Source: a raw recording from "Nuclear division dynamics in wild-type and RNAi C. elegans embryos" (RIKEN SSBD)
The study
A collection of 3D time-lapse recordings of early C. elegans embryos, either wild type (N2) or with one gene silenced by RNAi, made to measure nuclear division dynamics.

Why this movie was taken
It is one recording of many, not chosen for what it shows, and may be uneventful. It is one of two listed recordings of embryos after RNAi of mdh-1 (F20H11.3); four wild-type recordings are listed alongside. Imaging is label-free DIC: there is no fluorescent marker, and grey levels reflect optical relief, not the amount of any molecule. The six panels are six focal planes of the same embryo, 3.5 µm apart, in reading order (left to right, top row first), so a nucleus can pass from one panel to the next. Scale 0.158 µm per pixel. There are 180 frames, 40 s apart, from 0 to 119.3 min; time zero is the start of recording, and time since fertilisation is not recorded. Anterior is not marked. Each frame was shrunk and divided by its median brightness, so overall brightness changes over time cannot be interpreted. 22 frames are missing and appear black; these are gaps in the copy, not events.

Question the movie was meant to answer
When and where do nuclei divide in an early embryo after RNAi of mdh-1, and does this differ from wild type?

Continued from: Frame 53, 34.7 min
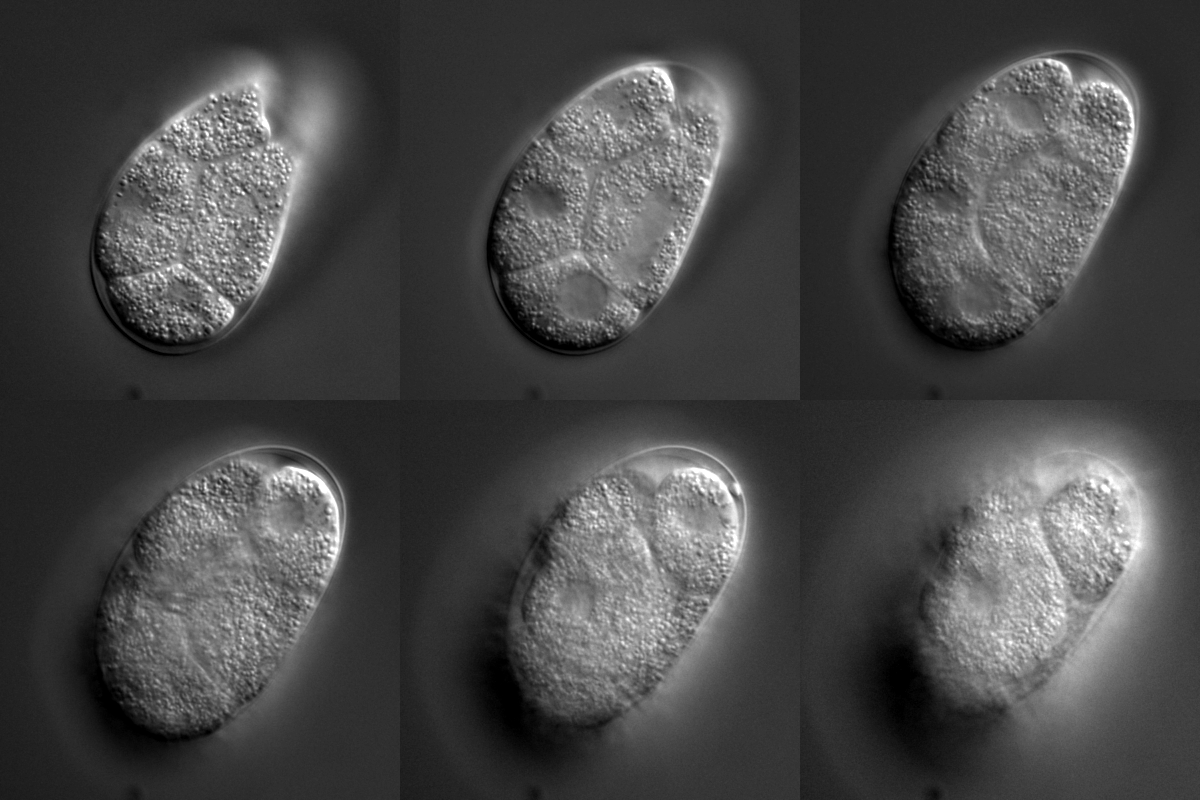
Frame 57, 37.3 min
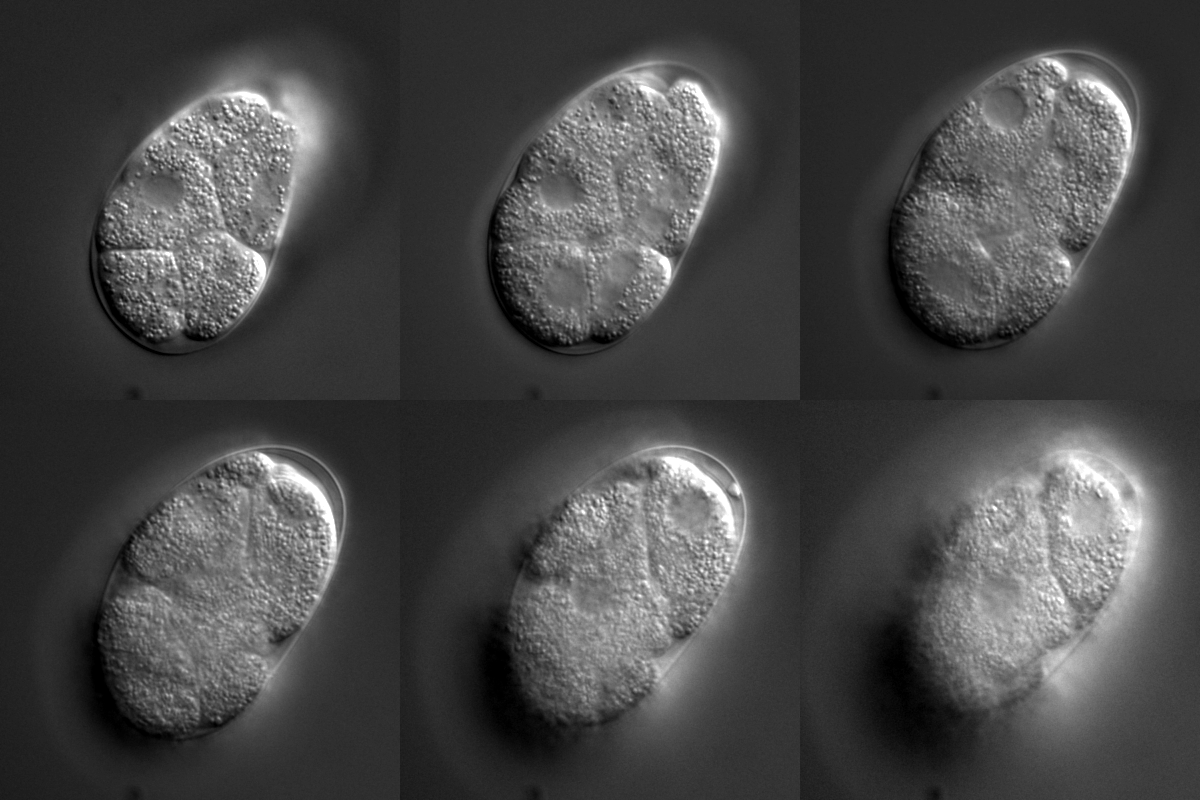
EMS completes cytokinesis, bringing the embryo to the seven-cell stage. At 34.7 to 35.3 min, its long clear zone still marks an undivided cell, probably in anaphase by the end. By 37.3 min, a deep cleft separates an anterior MS from a rounded E cell against P2. The furrow formed between 35.3 and 37.3 min, so its ingression was not seen. Each daughter contains a clear zone, probably a nucleus starting to re-form. In wild type, P2's Wnt signal lowers nuclear POP-1 in E, making it the gut founder.

As spindle elongation and furrowing push E posteriorly, P2 shifts sideways and their boundary turns toward the long axis. P2's round nucleus becomes a larger, softer-edged clearing, suggesting its envelope is breaking down, though tilt could contribute.

The AB daughters have re-entered interphase: their nuclei are larger and rounder, and two in the ABp territory at different depths now support ABp's division. Lineage order remains normal, with no obvious mdh-1 RNAi delay.

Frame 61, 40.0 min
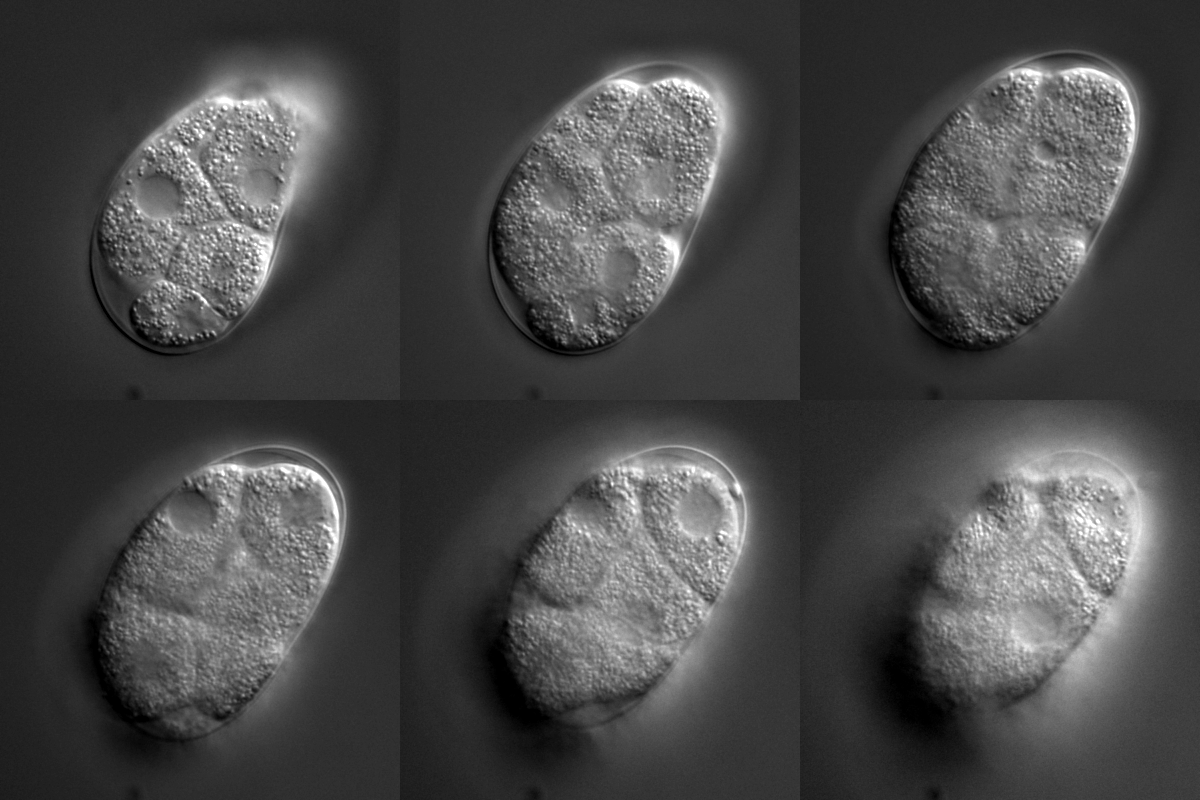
P2 now divides, completing the third round in order and bringing the embryo to the eight-cell stage. At 38.0 min its clear zone is still one elongated region, probably containing the spindle. By 39.3 min an indentation has formed on its outer side, and by 40.0 min a boundary sets off a small, rounded posterior cell, with a gap beneath the shell. This is probably P3, touching E; the larger C would lie toward ABp, with its nucleus probably re-forming deeper. In wild type, P2 reverses its polarity, placing germline P3 beside E. The size and position here fit, though closure in the deep planes is unclear.

MS and E enlarge their nuclei in interphase, while the visible AB-daughter nuclei remain round. Nuclei on the E–MS side rise and those opposite sink by about one plane, so the cells are rolling about the long axis. Chiral cortical flow or division-driven repacking could contribute. P2 furrows some two to four minutes after EMS, whose own ingression was not seen, with no obvious mdh-1 RNAi delay.

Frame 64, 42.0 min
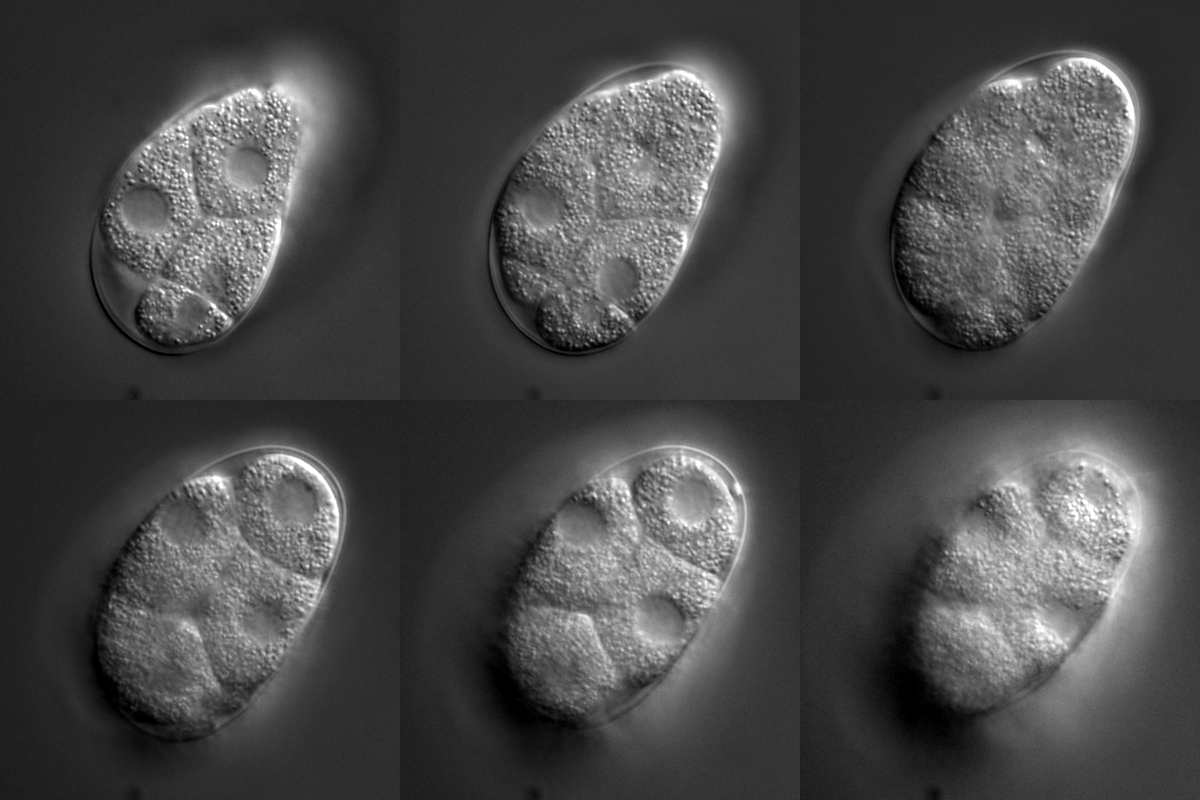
The eight-cell embryo is between division rounds: its AB, MS and E cells are in interphase or prophase while P2's daughters rebuild their nuclei. MS and the visible AB daughters keep smooth, sharply bounded nuclei, and none has lost its outline, so the next AB-lineage mitosis has not begun. In probable P3, a small pale clearing broadens and rounds, as expected when nuclear import swells a newly sealed nucleus. Deeper, a boundary sharpens around a large posterior cell, probably C, but its nucleus remains indistinct.

The cells repack quickly, mostly by 41.3 min. The notch between MS and E closes and their contact flattens, probably as adhesion spreads after cytokinesis. The deep anterior AB daughter changes from tapered to rounded. Nuclei of MS and two deep cells on the same side appear shallower, while those opposite extend deeper, so rolling about the long axis continues after P2's furrowing. That suggests furrowing alone does not drive it; cortical flow or relaxing contacts could contribute. No mdh-1 RNAi delay is evident.

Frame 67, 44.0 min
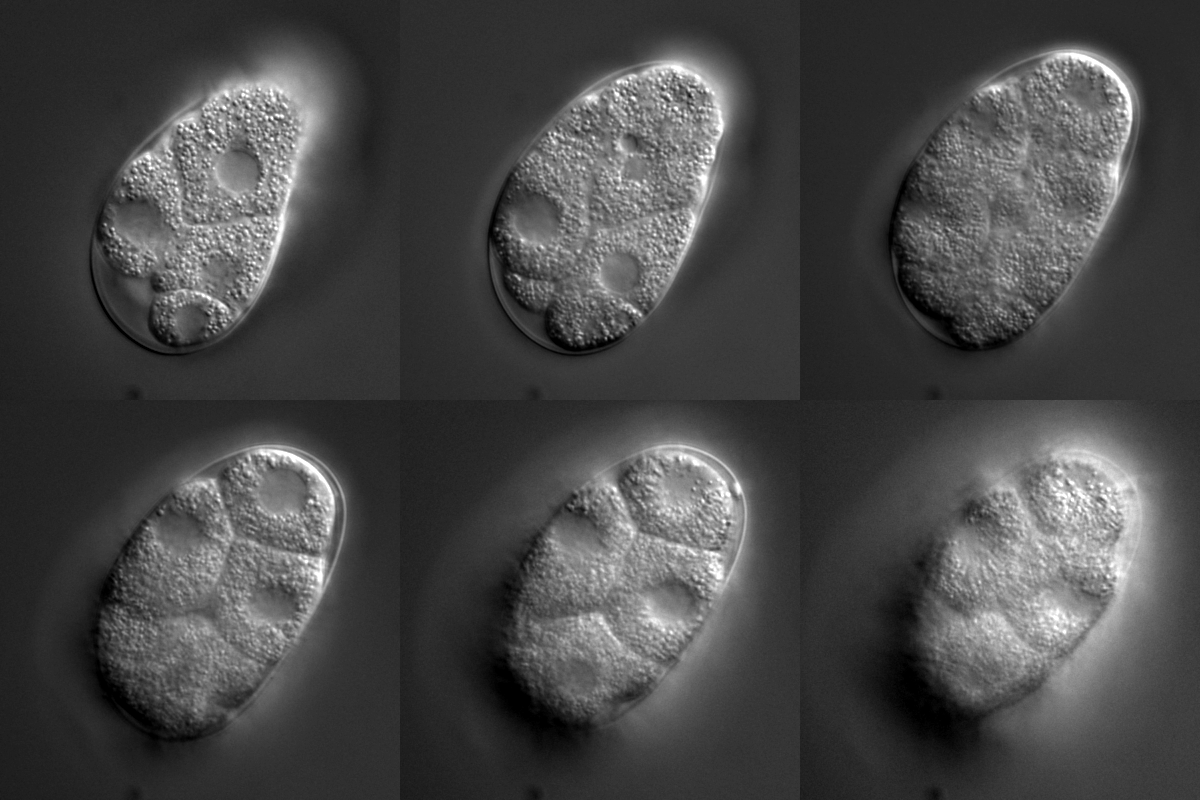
The embryo remains at eight cells, but the leading cells appear to be in late prophase, preparing for the fourth round. In one anterior AB daughter, the nucleus was large and sharply bounded at 42.0 min; by 44.0 min its edge is softer, and a shallow AB nucleus opposite MS and E also blurs. Both still exclude granules, so envelope breakdown is not established, and movement out of focus could contribute. MS and E keep crisp nuclei, so their slower clocks already set them apart from the AB cells.

P2's daughters finish rebuilding their nuclei: P3's becomes round and distinct, and a faint clearing now appears deep in probable C, supporting the earlier identification.

A small clear pit beneath MS's nucleus, already present one plane deeper at 42.0 min, rises with it. It is therefore probably a space where inner cell surfaces meet, carried along as the cells go on rolling.

Contacts shift mainly between 42.7 and 43.3 min. The deep anterior cell's boundary swings toward transverse, and a small notch later opens between two shallow neighbours. Cortical tension probably drives this repacking, perhaps helped by early mitotic rounding. No mdh-1 RNAi delay is evident.

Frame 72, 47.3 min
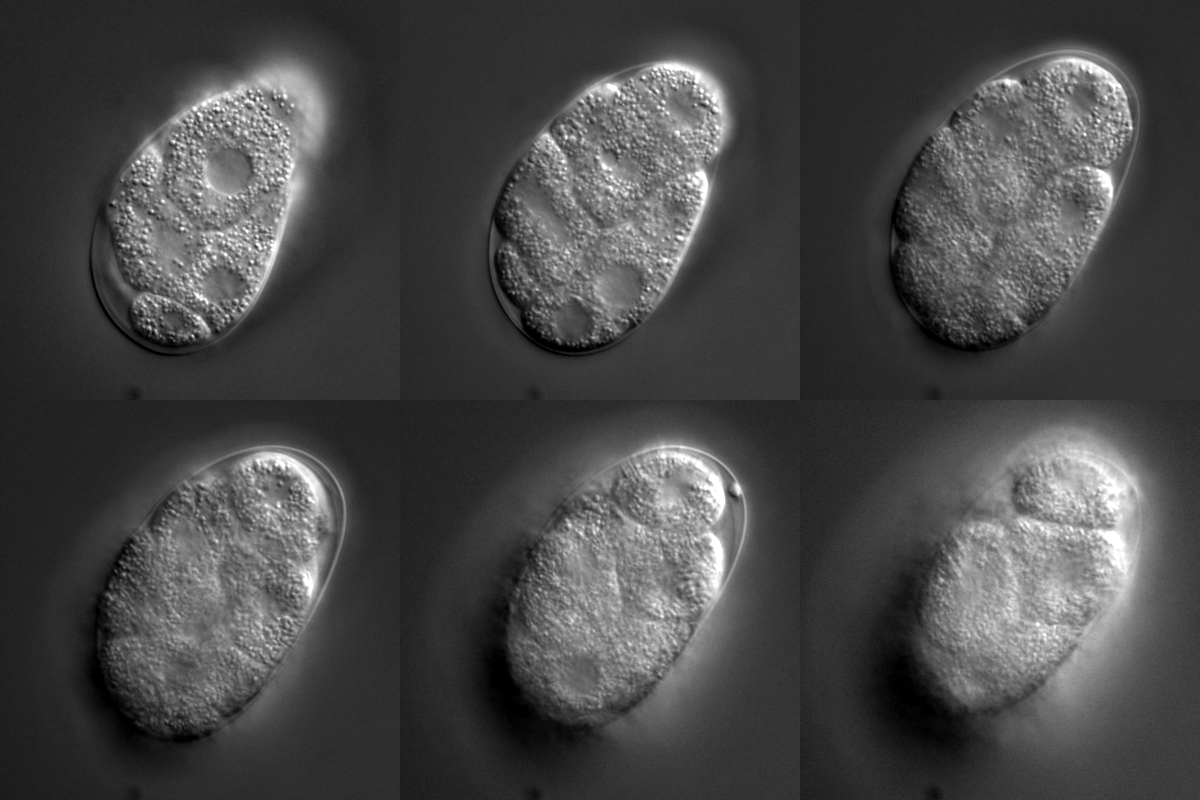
The four AB-lineage cells now enter their next mitosis nearly together, starting the fourth round, while MS and E remain in interphase or prophase. The anterior cell and its deep neighbour lose their crisp nuclear outlines between about 44.7 and 46.0 min. The other two follow by about 46.7 min, so this confirms the late prophase suspected at 44.0 min. By 47.3 min, one deep AB cell and the shallow one each hold a long granule-poor zone, probably a metaphase or anaphase spindle. The other two have clear areas spread across several depths, so their spindles may be tilted. No new furrow is certain.

The cells also change shape, mainly after 46.0 min: the existing contact between two AB cells opens into a notch and space appears under the shell. Mitotic cortical tension and spindle elongation probably drive this, pushing neighbours such as P3, whose nucleus now lies deeper.

MS, E and P3 keep round nuclei, and probable C a faint one. The roughly 15-minute AB interval resembles the last, with no obvious mdh-1 RNAi delay.

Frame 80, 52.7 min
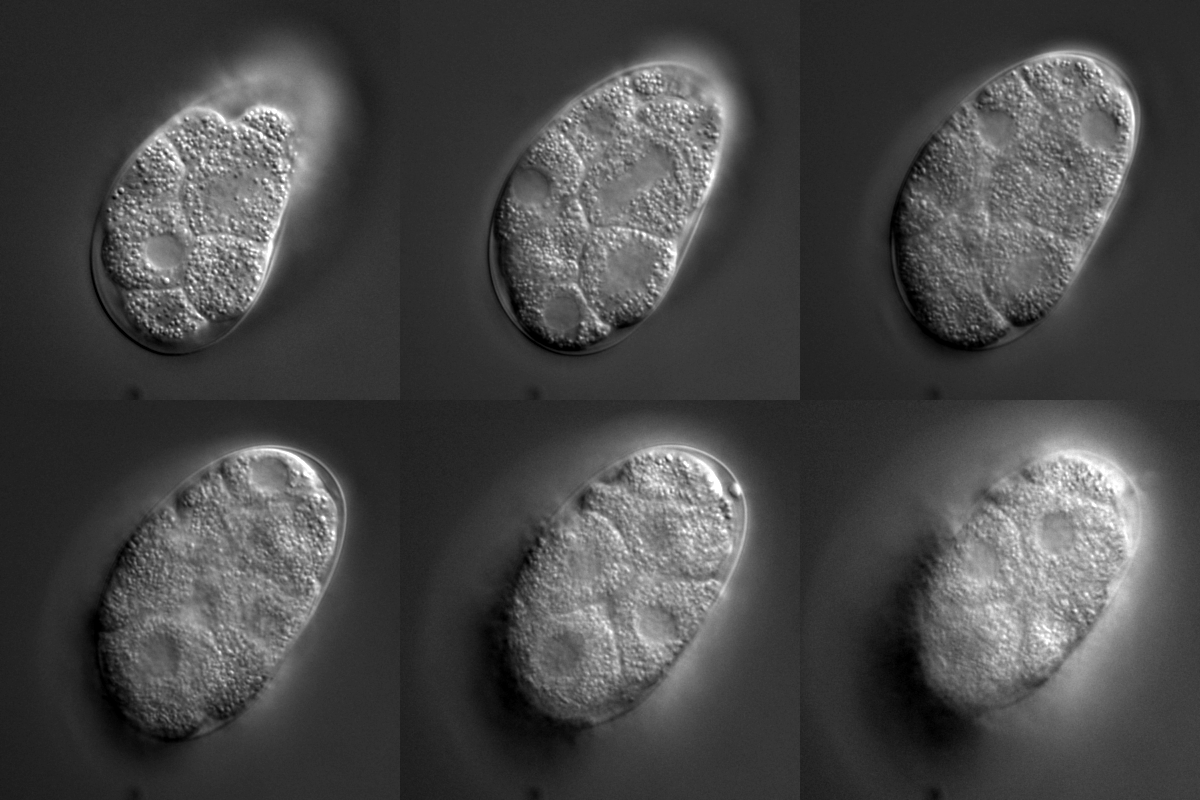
The four AB-lineage cells complete their fourth-round division while MS enters mitosis, so the embryo probably reaches 12 cells: eight AB descendants plus MS, E, C and P3. By 49.3 min new boundaries separate shallow AB daughters beside MS and E, and deeper cells are also being partitioned, though overlap prevents a complete count. The AB daughters then rebuild their nuclei, which grow from small clearings at 50.0 min into rounder, smoother compartments by 52.7 min.

MS keeps a sharply bounded nucleus at 50.0 min, but its edge softens at 50.7 min and is lost by 52.0 min. By 52.7 min MS holds an elongated granule-poor band, probably a metaphase or early anaphase spindle, oblique to the long axis with no furrow. E's enlarged nucleus is also softening, probably near envelope breakdown. P3 and probable C still have round nuclei.

The deep AB notches largely close as the new daughters flatten together, probably through adhesion and relaxing mitotic tension. MS follows the AB cells by about six minutes, preserving lineage order, with no obvious mdh-1 RNAi delay.

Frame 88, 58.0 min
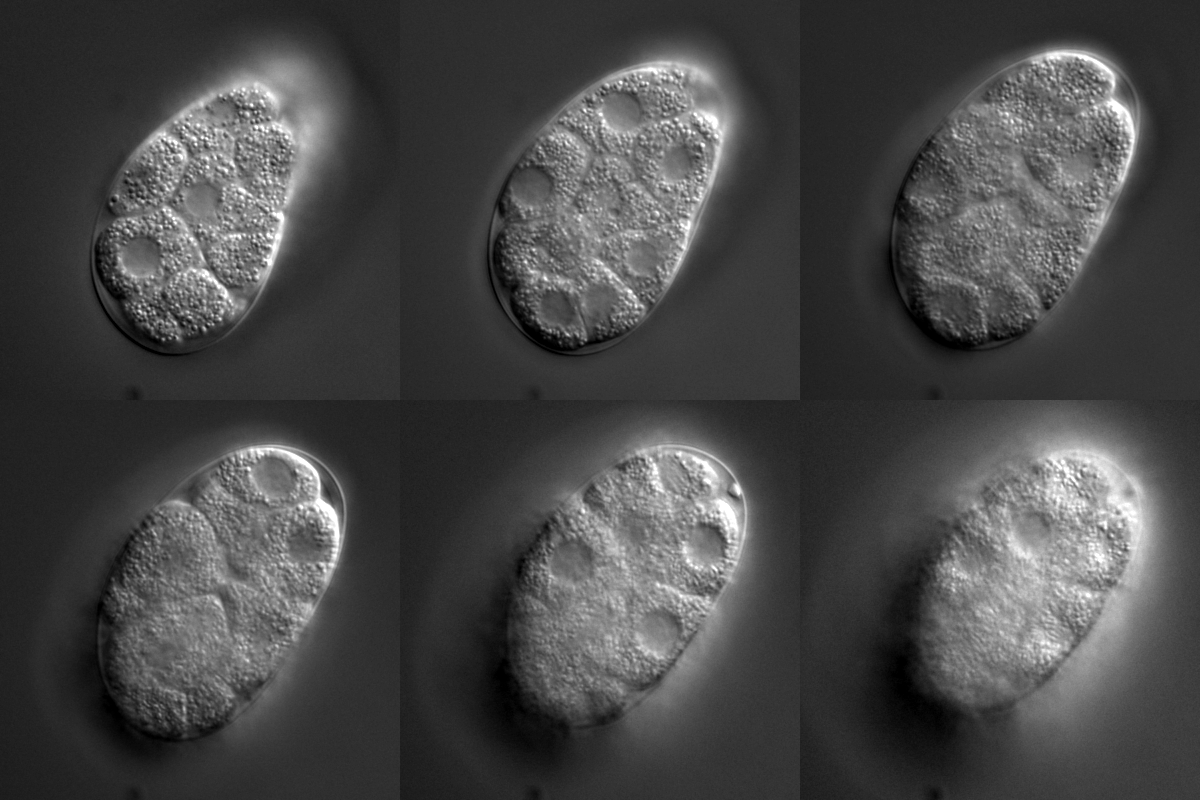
MS and then E complete their divisions, taking the embryo to about 14 cells, and C enters mitosis behind them. MS begins furrowing at 53.3 min, and by 54.7 min a boundary divides its territory. E's nucleus gives way to a clear zone stretched along the long axis by 54.7 min. A partition appears at 55.3–56.0 min, probably separating anterior Ea from posterior Ep beside P3. By 58.0 min, small round nuclei in the probable MS and E daughters indicate re-formed envelopes. In wild type these E cells later move inward to found the gut; no inward movement is established here.

C's large deep nucleus stays distinct to 56.0 min, softens at 57.3 and is lost by 58.0, probably reflecting envelope breakdown; no furrow is visible. P3 still has a round nucleus, while the AB daughters show larger, sharper interphase nuclei.

Clefts open between rounded cells under the shell, probably through cortical tension and division-driven repacking. The order MS, E, C, with P3 last, shows no obvious mdh-1 RNAi defect.

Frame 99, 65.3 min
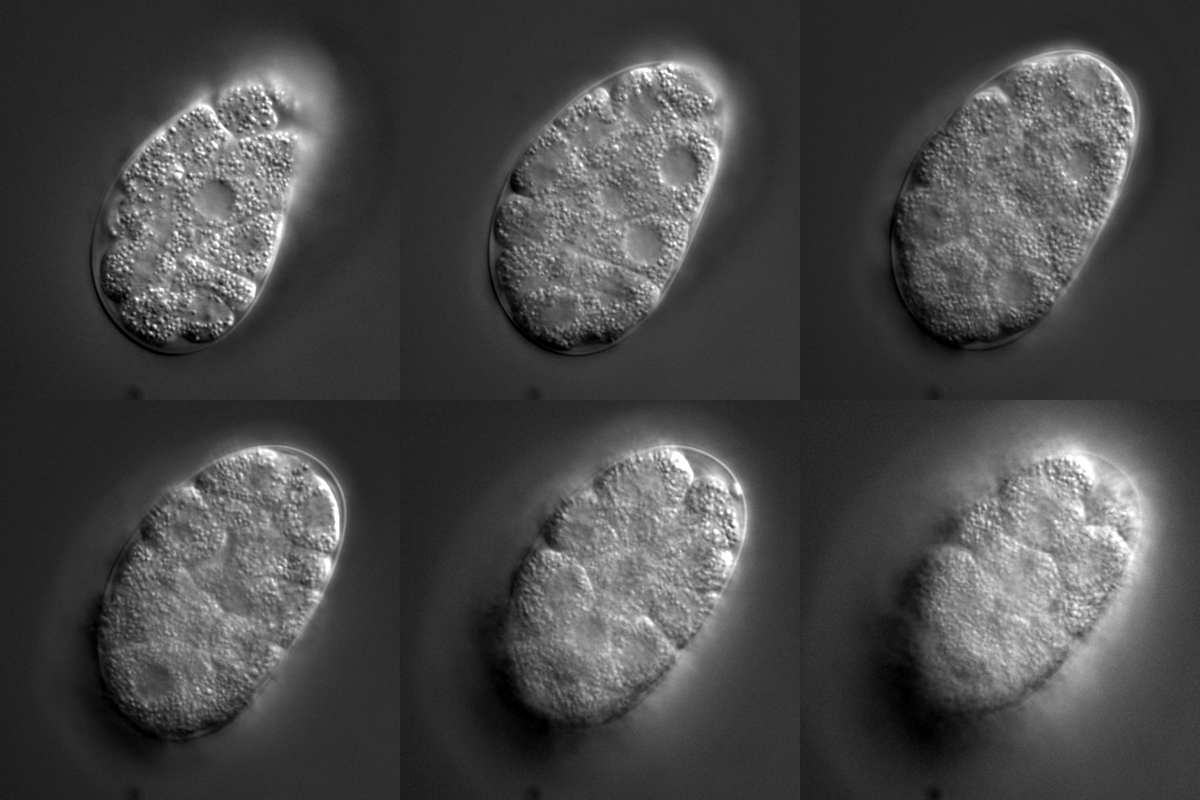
The eight AB descendants enter their fifth mitosis as a near-synchronous group, C completes the division it had begun, and P3 divides alongside them. C's territory is partitioned between 58.0 and about 60.6 min, and a round clearing re-forms in a posterior daughter, probably bringing the embryo to 15 cells. AB nuclei are still mostly recognisable at 61.3 min, though a deep anterior one is already hazy. Most have lost their outlines by 64.0 min, indicating envelope breakdown.

By 65.3 min, new clefts isolate rounded anterior cells in shallow and deep planes, so cytokinesis has probably begun, although overlap prevents a count. The roughly 16–17-minute interval is close to the previous AB cycle.

P3's nucleus is round at 61.3 min, softens at 62.7 and becomes a long clear zone by 64.0. At 65.3 min granule-poor areas lie in its two halves with a notch between them, so the germline cell is probably in anaphase or early cytokinesis, about 25 minutes after its birth.

The probable MS and E daughters instead enlarge smooth interphase nuclei, showing that timing remains lineage-specific. The E cells show no clear ingression, and no mdh-1 RNAi delay is obvious.

